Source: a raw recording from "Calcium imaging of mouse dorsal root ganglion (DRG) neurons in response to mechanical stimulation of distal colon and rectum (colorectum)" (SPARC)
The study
The authors removed mouse colorectum with its spinal nerves and attached DRGs, kept them in Krebs solution at 32–34°C, and recorded DRG neurons during mechanical and chemical stimulation of the colorectum, to characterize these afferents and locate them among ganglia.

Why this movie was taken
It is one of many recordings across mice, ganglia and stimuli, not chosen for its content. It films the L6 DRG of a male mouse (17.2 weeks, saline group). VGLUT2 sensory neurons express GCaMP6f (brighter when calcium rises); only a small share of a ganglion's neurons serve the colon. The stimulus, inferred from the file name, is probably graded colorectal distension (15 to 60 mmHg); onset times are not recorded. Top: widefield fluorescence, reduced in size. Bottom: the same field, aligned, showing each spot's rise over baseline relative to its surroundings (black none, white 4%), lightly smoothed in space and time; it hides field-wide changes, and movement, focus shifts or debris can light it up. 175 frames over about 35 s (estimated), one in 12 kept, so brief events can be missed. Scale not recorded.

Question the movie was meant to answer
Do any neurons in this ganglion change their calcium signal during colorectal stimulation, and if so which, when and for how long?

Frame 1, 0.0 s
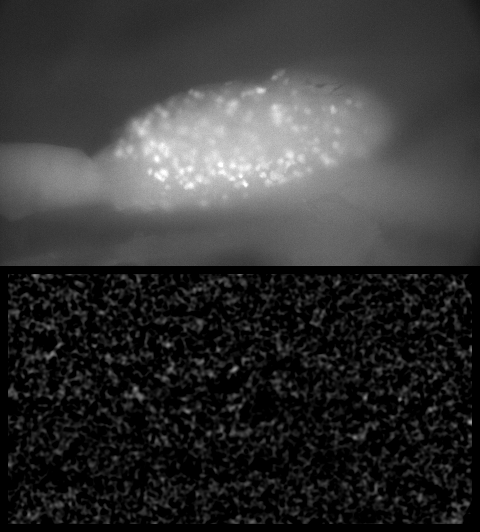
The L6 dorsal root ganglion is resting, with no neuron standing out as active. It holds the cell bodies of pseudounipolar sensory neurons, each with one axon branch running to the periphery and another toward the spinal cord. The pale cord entering at one end of the ganglion is the attached nerve or root carrying these axons. In mice, L6 supplies much of the colorectum's pelvic-nerve innervation. When the gut wall stretches, mechanosensitive channels in the endings depolarize them. The resulting spikes travel to the ganglion and invade the cell body, where voltage-gated calcium channels open and GCaMP6f brightens. Distension, the probable stimulus, should therefore light up only the few colon-supplying neurons, and high-threshold ones only at stronger pressures.

Dozens of VGLUT2-lineage cell bodies already glow, most crowded along one long edge and toward the nerve end. This is probably baseline fluorescence, differing with GCaMP6f expression, resting calcium and depth; deeper or out-of-focus neurons likely add the haze. A bright cell is thus not necessarily a firing one. The rise-over-baseline map shows only faint speckle, equally present outside the ganglion, so it is noise rather than calcium signals. Whether distension has begun cannot be told.

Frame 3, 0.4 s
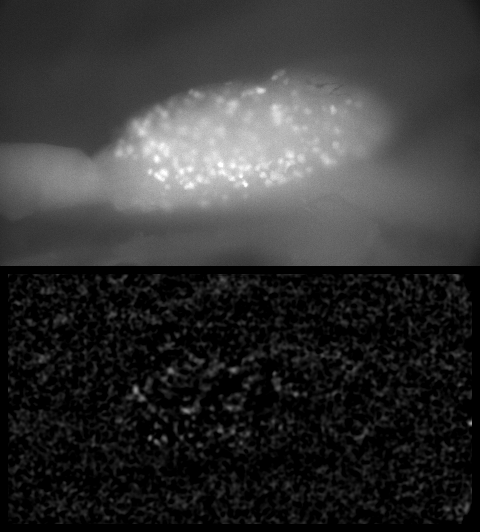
No neuron in the ganglion shows a convincing calcium response yet. Faint signals stand out better from a quieter speckle around bright cell bodies near the nerve end, in the interior and on the margin. They are weak, only part of the 4% scale, and several were already present at the start. The ganglion itself does not move over this interval. A fixed pattern of spots, arcs and rings therefore fits a small baseline or focus offset better than spiking. Colon afferents responding to distension should instead appear as a few separate, cell-sized spots that rise within a fraction of a second and decay more slowly.

One small cell in the half away from the nerve behaves differently. Its fluorescence falls from about 3% above rest to about 1% within 0.4 s, as if it were clearing calcium from a spike fired just before the recording began. So few frames make this only a possibility. The marginal spot is the steadiest signal, and its persistence could reflect raised calcium or the same offset.

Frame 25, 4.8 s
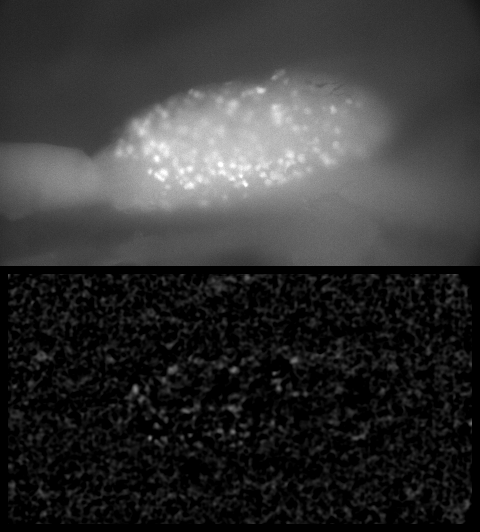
The ganglion stays essentially quiet over these four seconds, with no neuron producing a sustained rise and decay. The spot on the margin and the group near the nerve end hold nearly constant. A burst of spikes would normally give a fast GCaMP6f rise and a slower fall, so this steadiness favours a small baseline or focus offset, although steady low-rate firing remains possible. A faint arc also persists just beyond the ganglion's edge, where no labelled cell bodies are visible. It fits the same offset, because the tissue keeps still throughout.

The one new candidate is a cell-sized spot in the half away from the nerve, toward the upper edge, over a small, dim cell body. Its fluorescence rises from about 1% to nearly 3% at 4.6–4.8 s. In this kind of preparation a single spike raises somatic GCaMP6f by about 3% (PMC6513768), so one or two spikes could explain it. It could also be flicker. Nothing yet indicates that distension has recruited colon afferents.

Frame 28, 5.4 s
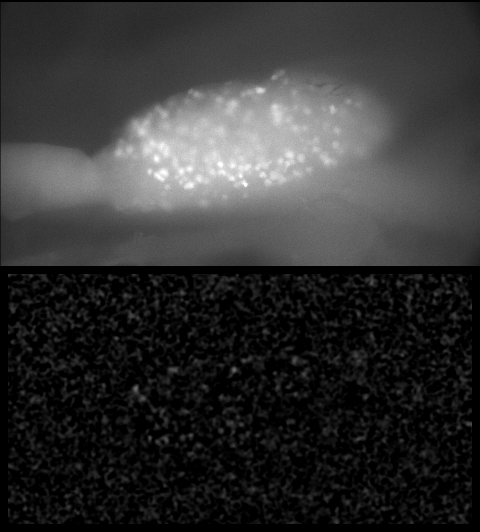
The ganglion is displaced or refocused at about 5.2 s, after five still seconds, and a far-end neuron may just be starting to respond. The candidate near the upper edge sinks toward the speckle together with the spots beside it, those in the interior and, more weakly, the arc outside the ganglion. Separate neurons would be unlikely to lose calcium in step with tissue that has no labelled cell bodies, so this shared loss reports movement rather than physiology. The displacement itself may be informative. Filling the colorectum could tug on the attached nerve, so this could mark the start of distension. In another distension recording of this same ganglion the tissue also moves at about 4.9 s.

The neuron at the far end has risen about 2–3% above its level of a half-second earlier. That is still too small and too close to the movement to call a response. The spot on the margin toward the nerve end outlasts most others but stays dim, as expected of an offset along a bright edge.

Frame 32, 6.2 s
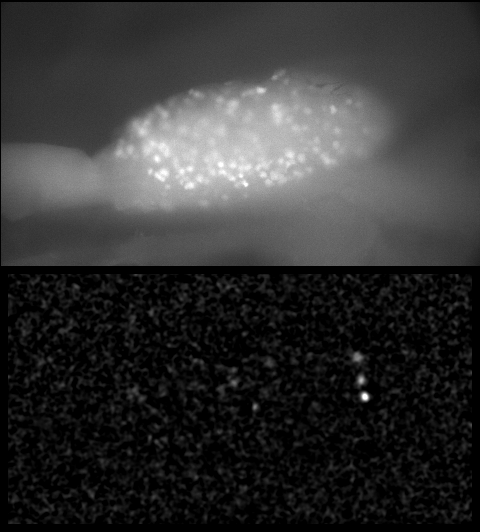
At least one and probably three neurons at the end of the ganglion away from the nerve respond, the first convincing activity here. Three separate, cell-sized spots are clear by 5.6 s and strengthen through 6.2 s. The one farthest from the upper edge climbs fastest, from about 5.2 s to nearly 8% by 6.2 s, over a small, faint cell body. The middle one reaches about 4%, and the broad, diffuse one nearest the upper edge is probably deeper or out of focus. Spikes arriving from the periphery, opening calcium channels faster than calcium is cleared, would produce this sustained climb.

The rise coincides with the tissue displacement at about 5.2 s, which also explains why the marginal spot fades. Movement alone would hardly produce so large and compact a rise over a faint soma. The two weaker neighbours are less secure. Shared timing instead suggests a common cause, probably a distension step that both tugs the tissue and excites colon afferents, although no pressure record shows this. Differences in firing rate, GCaMP6f level or depth could explain the unequal rises. A fourth, dim interior spot rises about 2–3% at the same moment and remains a candidate.

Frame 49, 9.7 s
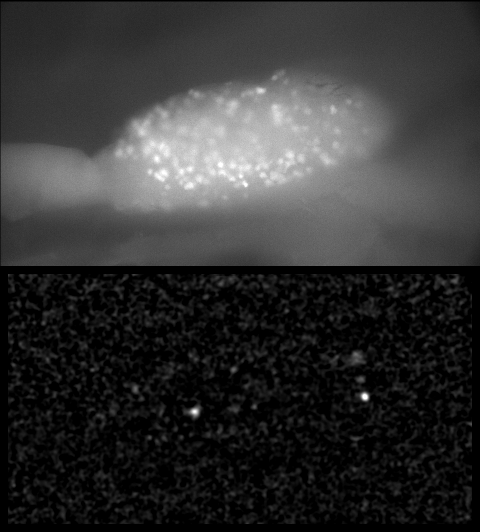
The first responding neuron at the far end stays active while its two neighbours wane and a new neuron joins. The first cell keeps its signal near the top of the 4% scale from 6.2 to 9.7 s, sagging only slightly. GCaMP6f returns to rest within one to two seconds of a spike in these somata (PMC6513768), so this neuron is probably still firing, as a slowly adapting afferent would. The middle cell fades from about 8.4 s and the diffuse one more gradually, so their firing has probably slowed. Their different time courses support separate neurons rather than one shared movement. The small cell near the upper edge that flickered at 4.8 s brightens again for about a second around 7.0 s, by roughly 3%, which could be a spike or two.

A neuron in the interior of the nerve-side half starts to rise at about 8.7 s and is bright by 9.7 s, over haze with no distinct cell body, so it may be dim or deep. It starts more than three seconds after the far-end cell and the displacement. That could mean slow recruitment, a higher threshold or spontaneous firing. The dim interior candidate stayed raised until about 9 s but never grew.

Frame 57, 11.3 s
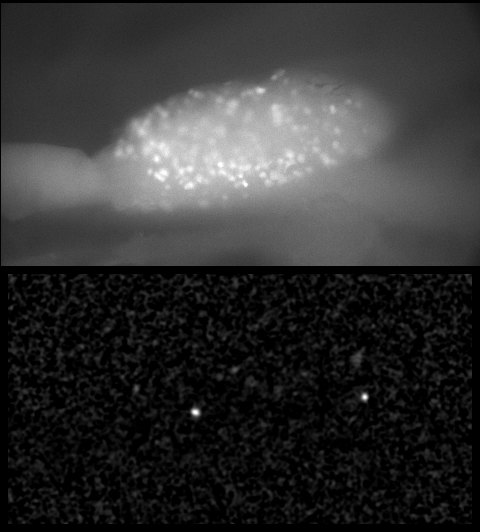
The interior neuron in the nerve-side half reaches its full response while the first responder at the far end slowly declines. The nerve-side cell climbs to the top of the 4% scale by about 10.3 s and peaks near 10.7 s at about 7%. More than two seconds after onset its calcium entry still matches or outpaces clearance, so it is probably firing repeatedly rather than relaying one brief burst. A faint flank on its nerve-facing side fades by 11.3 s; this could be a process, a neighbour or slight movement.

The far-end neuron still exceeds its surroundings clearly, but its spot shrinks and dims from about 10.3 s, as its firing slows through adaptation or a weakening stimulus. The middle cell has returned to the speckle, and the diffuse one lingers weakly.

The tissue relaxes partly back at about 9.5 s and is displaced again at about 11.1 s. This would fit a roughly five-second stimulus, a short release and a second stimulus. The nerve-side cell peaks during the apparent release, so its firing does not simply follow the displacement. A bright-bodied far-end cell begins to rise as the second displacement arrives.

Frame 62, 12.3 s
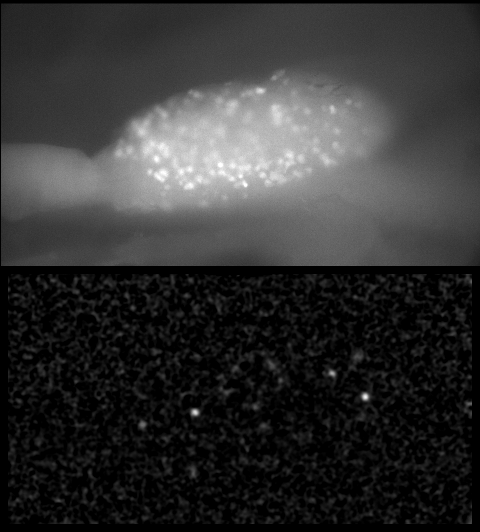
The crowded group near the nerve end gains a responding neuron just after the tissue is displaced for a second time, and the bright-bodied far-end cell strengthens. The bright-bodied cell gains from about 2% at 11.3 s to 4% at 12.3 s over its distinct soma. The crowded-group cell starts at about 11.5 s and reaches nearly 3%. Both began within about half a second of the displacement at 11.1 s, which the first displacement did not bring about. If pressure was stepped up, they may be afferents with a higher threshold than the first responder. A chance coincidence with spontaneous firing is not excluded.

The nerve-side interior spot dims gradually from about 11.7 s but stays well above its surroundings, so clearance now exceeds calcium entry. The first far-end neuron holds a plateau, as continued firing would.

A dim spot by the lower margin and faint arcs elsewhere in the interior also strengthen. They are probably produced by the displacement, unlike the compact rises over the two cells.

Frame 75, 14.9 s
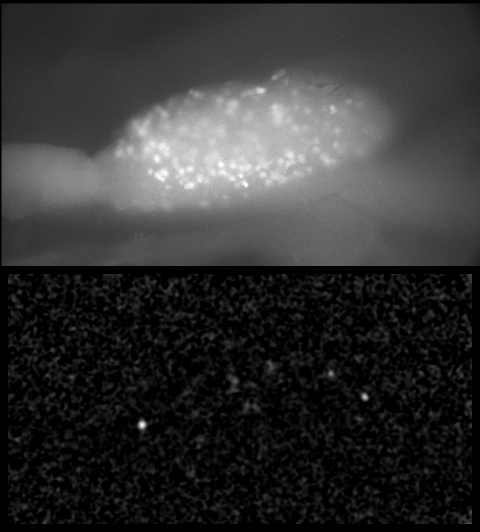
A neuron in the crowded group near the nerve end produces a clear calcium response while the neighbouring interior neuron returns to baseline. The crowded-group neuron rises gradually until 13.1 s, then jumps to the top of the 4% scale by 13.7 s. This probably reflects a few spikes followed by a faster burst. It holds through 14.1 s and has dimmed by 14.5 s, so firing has probably slowed and clearance now leads.

The interior neuron fades steadily and is lost in the speckle by 14.9 s, ending a response of about six seconds. The first far-end responder continues its slow decline, while the bright-bodied cell near it weakens but persists. The lower-margin spot faded, so it was probably not a response.

Such opposite courses in nearby cells argue against movement. They fit afferents with different thresholds or adaptation, but staggered spontaneous firing could look the same.

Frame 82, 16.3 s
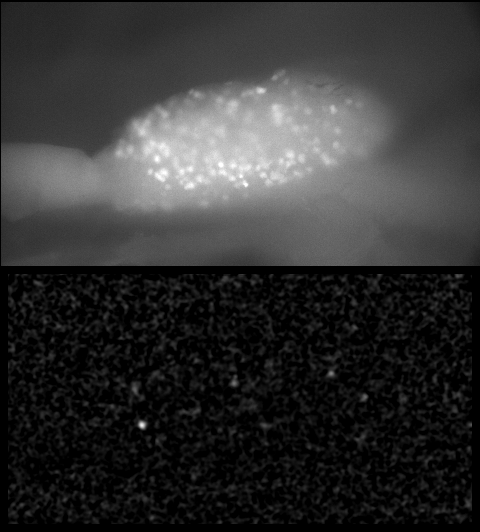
The neuron in the crowded group near the nerve end is still active, while the first responder at the far end fires less. The crowded-group cell dims until about 15.3 s, then brightens again by 15.7 s and holds through 16.3 s. A renewed run of spikes would explain this, as calcium entry again overtakes clearance, so my view that its firing was simply winding down was premature. The tissue keeps its focus through this dip, so the fluctuation is probably in the firing itself.

The first responder fades to a faint spot but is still about 3% above rest at 16.3 s. Its firing has slowed rather than stopped after more than ten seconds, as in a slowly adapting afferent. The bright-bodied cell nearby stays about 2–4% above rest, so it probably keeps firing at a low rate.

A faint, elongated signal appears near the nerve end at 16.3 s, as the tissue begins to relax, and is probably movement. The different courses still favour independent neurons, while the crowded-group cell has now been active for as long as the tissue has been displaced.

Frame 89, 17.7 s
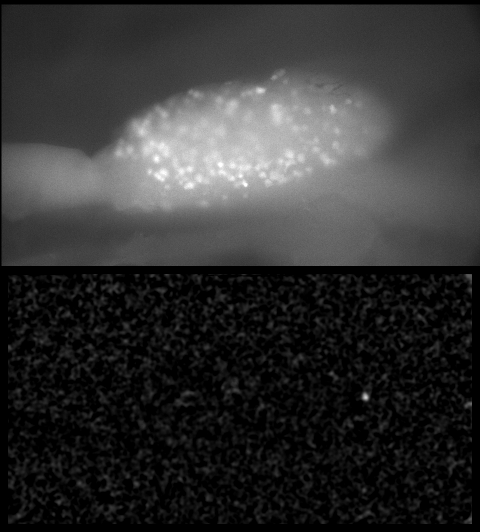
The neuron in the crowded group near the nerve end stops firing as the tissue relaxes, and the first responder at the far end fires again. The tissue moves part of the way back at about 16.2–16.4 s. The crowded-group signal falls from nearly 5% at 16.5 s to the speckle by about 17.3 s, ending a response of almost six seconds. So quick a decay, with a half-time well under a second, means that its spikes probably ceased together. Release of pressure on its endings would explain this, since firing began just after the previous displacement.

The first responder stays faint until 17.1 s, jumps from 3% to 5% at 17.3 s and remains there at 17.7 s. A fresh run of spikes reaching the same soma would explain this. The ganglion shifts again at 17.7 s, but the far-end rise came about 0.4 s earlier and stayed in one cell-sized spot, so movement did not create it. This neuron is therefore not timed purely by the displacement.

The bright-bodied far-end cell and the elongated candidate also fade.

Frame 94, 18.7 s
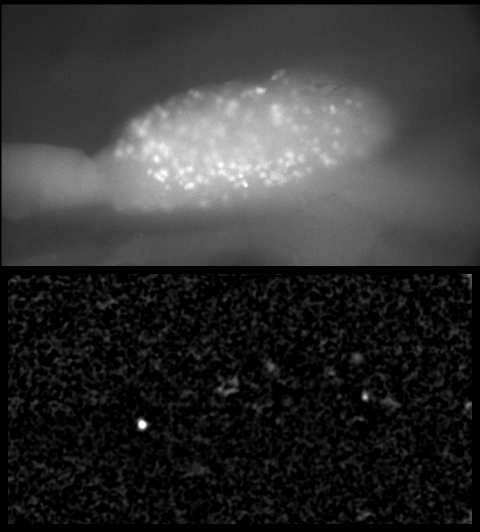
The neuron in the crowded group near the nerve end fires strongly again as soon as the tissue is displaced a third time. The displacement comes at about 17.7 s; the nerve-end signal is dim at 17.9 s, reaches nearly 6% by 18.1 s and 8% by 18.5 s. A high-frequency burst of spikes, opening many calcium channels in the soma within a fraction of a second, would explain so steep a rise. It occupies the same spot as the response that began near 11.5 s, so it is almost certainly the same cell after a pause. Twice now it has started just after a displacement and once stopped just after a release, which makes stepped distension the likelier drive than spontaneous bursting.

The far-end neuron holds until about 18.3 s and then weakens slightly. Near it, the diffuse signal toward the upper edge returns weakly, perhaps the deeper early responder. An interior ring and other faint patches strengthen alongside it, so the displacement could explain these weak signals. It would hardly produce the compact nerve-end response.

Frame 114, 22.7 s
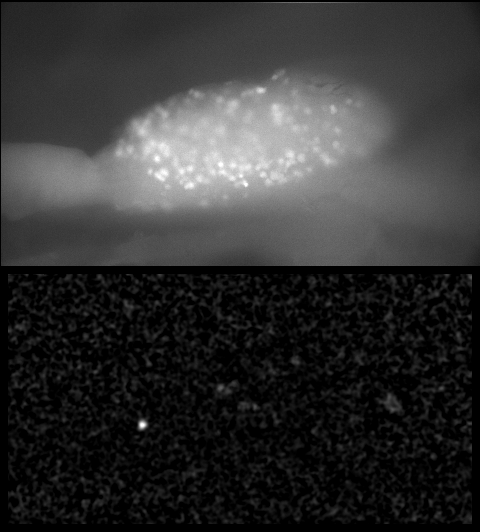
The neuron in the crowded group near the nerve end sustains its response for as long as the tissue stays displaced, while the first responder at the far end returns to baseline. The nerve-end cell holds at about 8–9% until 21.5 s and has sagged to about 5–6% by 22.7 s. A single spike would have decayed within two seconds, so this cell is probably still firing, with some adaptation late in the bout. This response is stronger and steadier than its previous one, as expected if pressure had been raised.

The first responder brightens once more at 19.3 s and then declines, reaching baseline by about 22.7 s. The middle far-end cell next to it brightens again, by about 2–3% at 18.9–19.9 s, in the same spot as its first response. A short run of spikes would explain this, although so small a signal during displacement is not secure.

A broad, dim signal at the ganglion's far tip strengthens by 19.5 s and persists. It overlies the tissue edge without a distinct cell body, so displacement is likelier than spiking, as for the shape-changing interior fragments.

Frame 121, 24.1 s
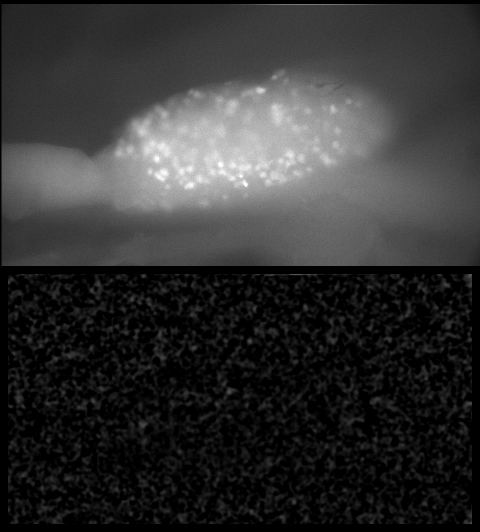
The neuron in the crowded group near the nerve end stops responding as the tissue moves back, leaving the ganglion without a clearly active cell for the first time since about 5.2 s. The tissue shifts back toward its resting position at about 22.6 s. The cell's signal falls smoothly from 22.7 s, is halved by 23.3 s and is near 1% by 23.9 s, ending a response of about six seconds. Spikes have probably ceased or become sparse, so pumps, exchangers and buffering now remove calcium faster than it enters. A decay this quick supports the view that firing had sustained the earlier plateau, rather than slow clearance after one burst.

The dim far-tip and interior signals fade over the same second, as expected when the displacement relaxes. Relaxation of the tissue and silence of the cell have now come together twice, so this pause probably marks release of the distending pressure, which unloads the endings in the gut wall. A further displacement is just beginning at 24.1 s.

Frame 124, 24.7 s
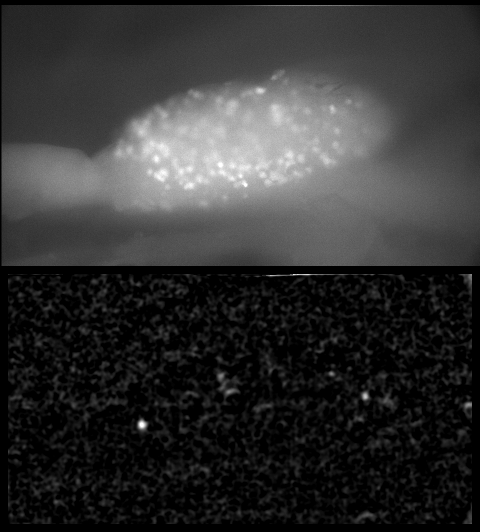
Three neurons respond almost together as the tissue is displaced for a fourth time. The displacement comes at about 24.2 s. The bright-bodied far-end cell and the crowded-group cell near the nerve end are already rising at 24.3 s, and the first far-end responder follows by 24.5 s. By 24.7 s they stand about 5–6% above rest. Fresh runs of spikes reopening calcium channels in each soma would explain this. The first responder and the crowded-group cell occupy the same spots as before, so these are probably the same two neurons after a pause.

Near-simultaneous onset in three separated cells, timed to a displacement, is difficult to explain by chance bursting. It makes a shared stimulus likely, probably another and perhaps stronger step of distension.

Interior arcs, and one beyond the ganglion, also strengthen from 24.3 s, so movement contributes to the weak signals. The bright-bodied cell is the most exposed to this, because a displaced bright soma leaves an offset. The other two climb far above those arcs, which favours real calcium entry.

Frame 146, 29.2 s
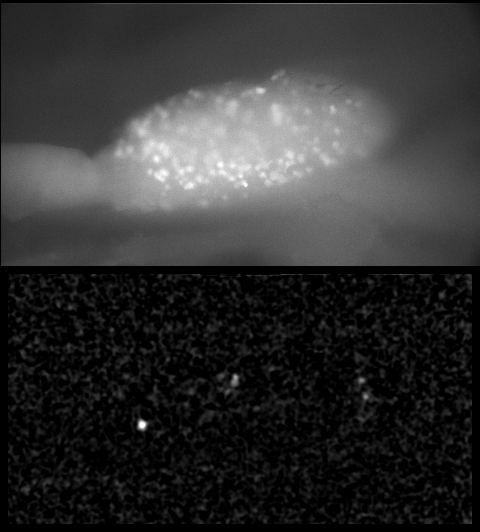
The far-end neuron completes a distinct calcium response while the crowded-group neuron near the nerve end keeps firing. The far-end spot reaches about 8% by 25.0 s and stays there until 27.4 s. It then falls to about 3% by 28.0 s and lingers at a low, fluctuating level. Its firing has probably slowed well before the tissue moves back, as in an adapting afferent. The position is that of the first responder, so this is another bout in that cell. The bright-bodied cell nearby fell within a second of its onset, as a short burst would.

The nerve-end neuron dips from 7% to about 5% between 27.4 and 28.4 s and recovers to nearly 7% by 29.2 s, so it fires on with a changing rate. Both cells began to fall just after a momentary shift at 27.3 s, which might reflect a small change in pressure. The two thus became active together but declined differently.

The middle far-end cell brightens to almost 3% at 29.0–29.2 s, in the same spot as at the start of the recording. The more compact interior signal follows the displacement and is less convincing.

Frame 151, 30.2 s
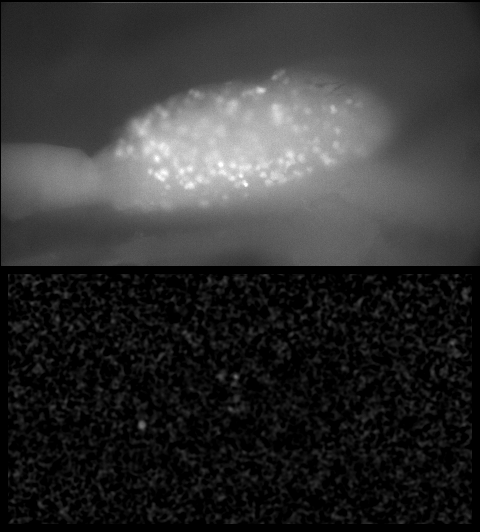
The neuron in the crowded group near the nerve end falls silent as the tissue relaxes once more, ending about five seconds of activity. The tissue moves back at about 29.1 s. The nerve-end signal is still nearly 6% at 29.4 s, then falls to about 2% by 30.2 s without leaving its cell-sized spot. Spikes have probably become sparse or stopped, so calcium extrusion and uptake now outpace entry. The course resembles its declines after 16.4 and 22.7 s, each of which also followed a tissue relaxation. Release of distending pressure is therefore the likeliest reason for this repeated switching off.

No other neuron takes over. The middle far-end cell holds near 3% until 29.6 s and is at baseline by 30.2 s. It outlasts the displacement by about half a second, so this was probably a weak, brief response. The first responder's residue also disappears. The interior signal weakens and breaks into fragments, as expected when movement rather than spiking had lit it.

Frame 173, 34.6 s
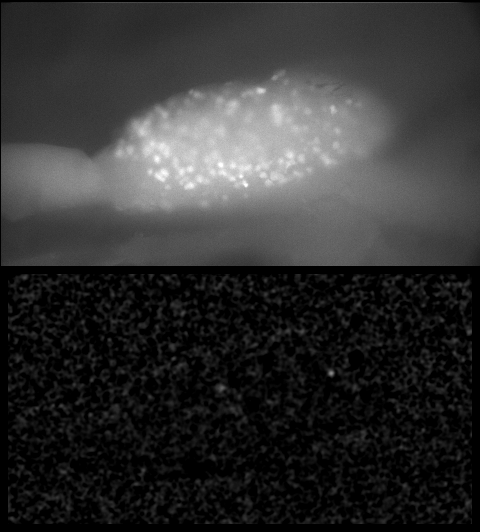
The neuron in the crowded group near the nerve end returns to baseline and stays there, while the bright-bodied far-end neuron probably begins a late response. The nerve-end signal is lost in the speckle by 31.0 s and does not return by 34.6 s. This is its longest silence since it first responded, and no sustained displacement like those that preceded its bouts occurs, so its drive has probably ended.

The far-end spot is absent at 33.0 s and appears within 0.2 s, rising by about 4% at 33.2 s. It weakens after 34.2 s but is still present at 34.6 s. It lies on the bright soma, in the same place as the signals that began near 11 and 24.3 s. A short run of spikes would explain it. The tissue is still when it starts, and shifts slightly only at about 34.1 s, so displacement did not cause the onset. It begins four seconds after the last tissue relaxation, so this late firing is more likely spontaneous or an after-effect than a direct response to distension.

Overall, a few neurons showed separate, often repeated calcium responses. Those of the crowded-group cell followed the tissue's displacements closely.

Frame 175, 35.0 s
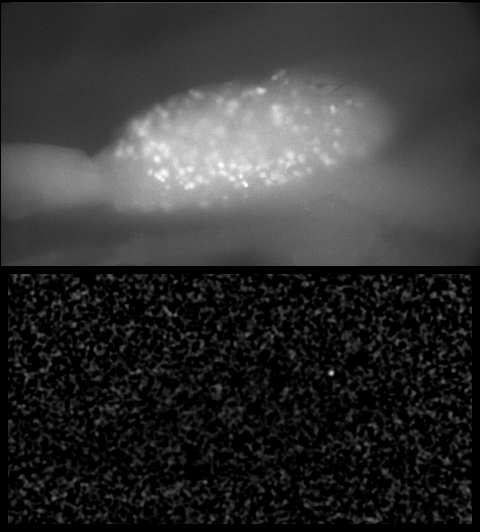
The bright-bodied far-end neuron probably keeps its calcium raised as the recording ends, while the rest of the ganglion is quiet. Its compact spot on the bright soma is dimmer at 34.6–34.8 s than at its start and brighter again at 35.0 s. Intermittent spikes that keep refilling calcium would explain a signal that fluctuates for almost two seconds without being lost. The last brightening is weak evidence of extra firing, because the speckle strengthens across the whole field in the same frame, probably from less averaging at the end of the recording. A slight tissue shift shortly before may also have contributed to the dimming.

The dim interior signal persists at 34.8 s and sinks into the speckle at 35.0 s. The far-end spot did not fade with it, so the two are probably unrelated. The crowded-group neuron near the nerve end stays silent. Because the movie stops here, the duration of this late response is unknown.

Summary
Sensory neurons in this L6 ganglion carry signals from peripheral endings toward the spinal cord. Spikes that invade a cell body open calcium channels, brightening GCaMP6f, and pumps, exchangers and buffering then restore resting calcium. The ganglion was essentially quiet until about 5.2 s. The tissue was then displaced in four periods of roughly five seconds, at about 5.2–9.5, 11.1–16.2, 17.7–22.6 and 24.2–29.1 s, probably the four distension steps tugging on the nerve. A far-end neuron responded from 5.2 s and declined slowly, with weaker signals from two probable neighbours. It fired again at 17.3–22.7 s and 24.5–29.4 s. A neuron in the crowded group near the nerve end was silent in the first period, then responded at about 11.5–17.3, 17.9–23.9 and 24.3–31 s. An interior neuron responded once, at about 8.7–14.9 s. A bright-bodied far-end cell was probably active from 11.1 s, briefly at 24.5 s and from 33.2 s to the end. Most other labelled neurons stayed at baseline.

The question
The movie largely answers it. Three neurons clearly changed their calcium signal, by about 7–9%: the first far-end responder (6.2 and 24.7 s), the interior cell (10.7 s) and the crowded-group cell (13.9, 18.7 and 25.1 s). The bright-bodied cell is probable; the middle far-end cell is weaker, and the diffuse one weaker still. The tissue displacement gives indirect stimulus timing. Another mouse's L5 ganglion, also recorded during probable distension, moved in four similar five-second periods, whereas this ganglion moved in one long period during luminal flow. Published protocols for this preparation use 15, 30, 45 and 60 mmHg for five seconds each (PMC6513768). The crowded-group cell was therefore probably driven by distension. The far-end cell probably was too, while the interior cell probably was not. Brief responses may have been missed, and no pressure record confirms the timing.

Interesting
First, the crowded-group cell switched on within about half a second of the last three displacements and began to fall within about 0.4 s of each ending. Silence in the first period suggests a threshold above the first pressure, as in high-threshold muscular afferents. It was also silent in the flow recording. Confidence in the distension drive is good, but low for the class: in a repeat distension at another depth, a cell at nearly the same site also responded in the first period, about half as strongly. Repeated steps around 15–30 mmHg with a pressure trace would settle its threshold.

Second, the far-end cell responded in the first period and also stayed active through the flow recording. Sensitivity to both stimuli is the profile of a muscular-mucosal afferent (PMC6513768). Confidence is moderate, because its second bout began about 0.4 s before the third displacement. Several repeats of each stimulus would test it.

Third, not all activity followed the stimulus. The interior cell peaked during an apparent release and ignored later steps; in the flow recording it fired before the tissue moved. The bright-bodied cell fired four seconds after the last step, and late in the flow recording too. These may be spontaneous discharges. Confidence is moderate; recording without stimulation, or with the peripheral nerve blocked, would show where they arise.

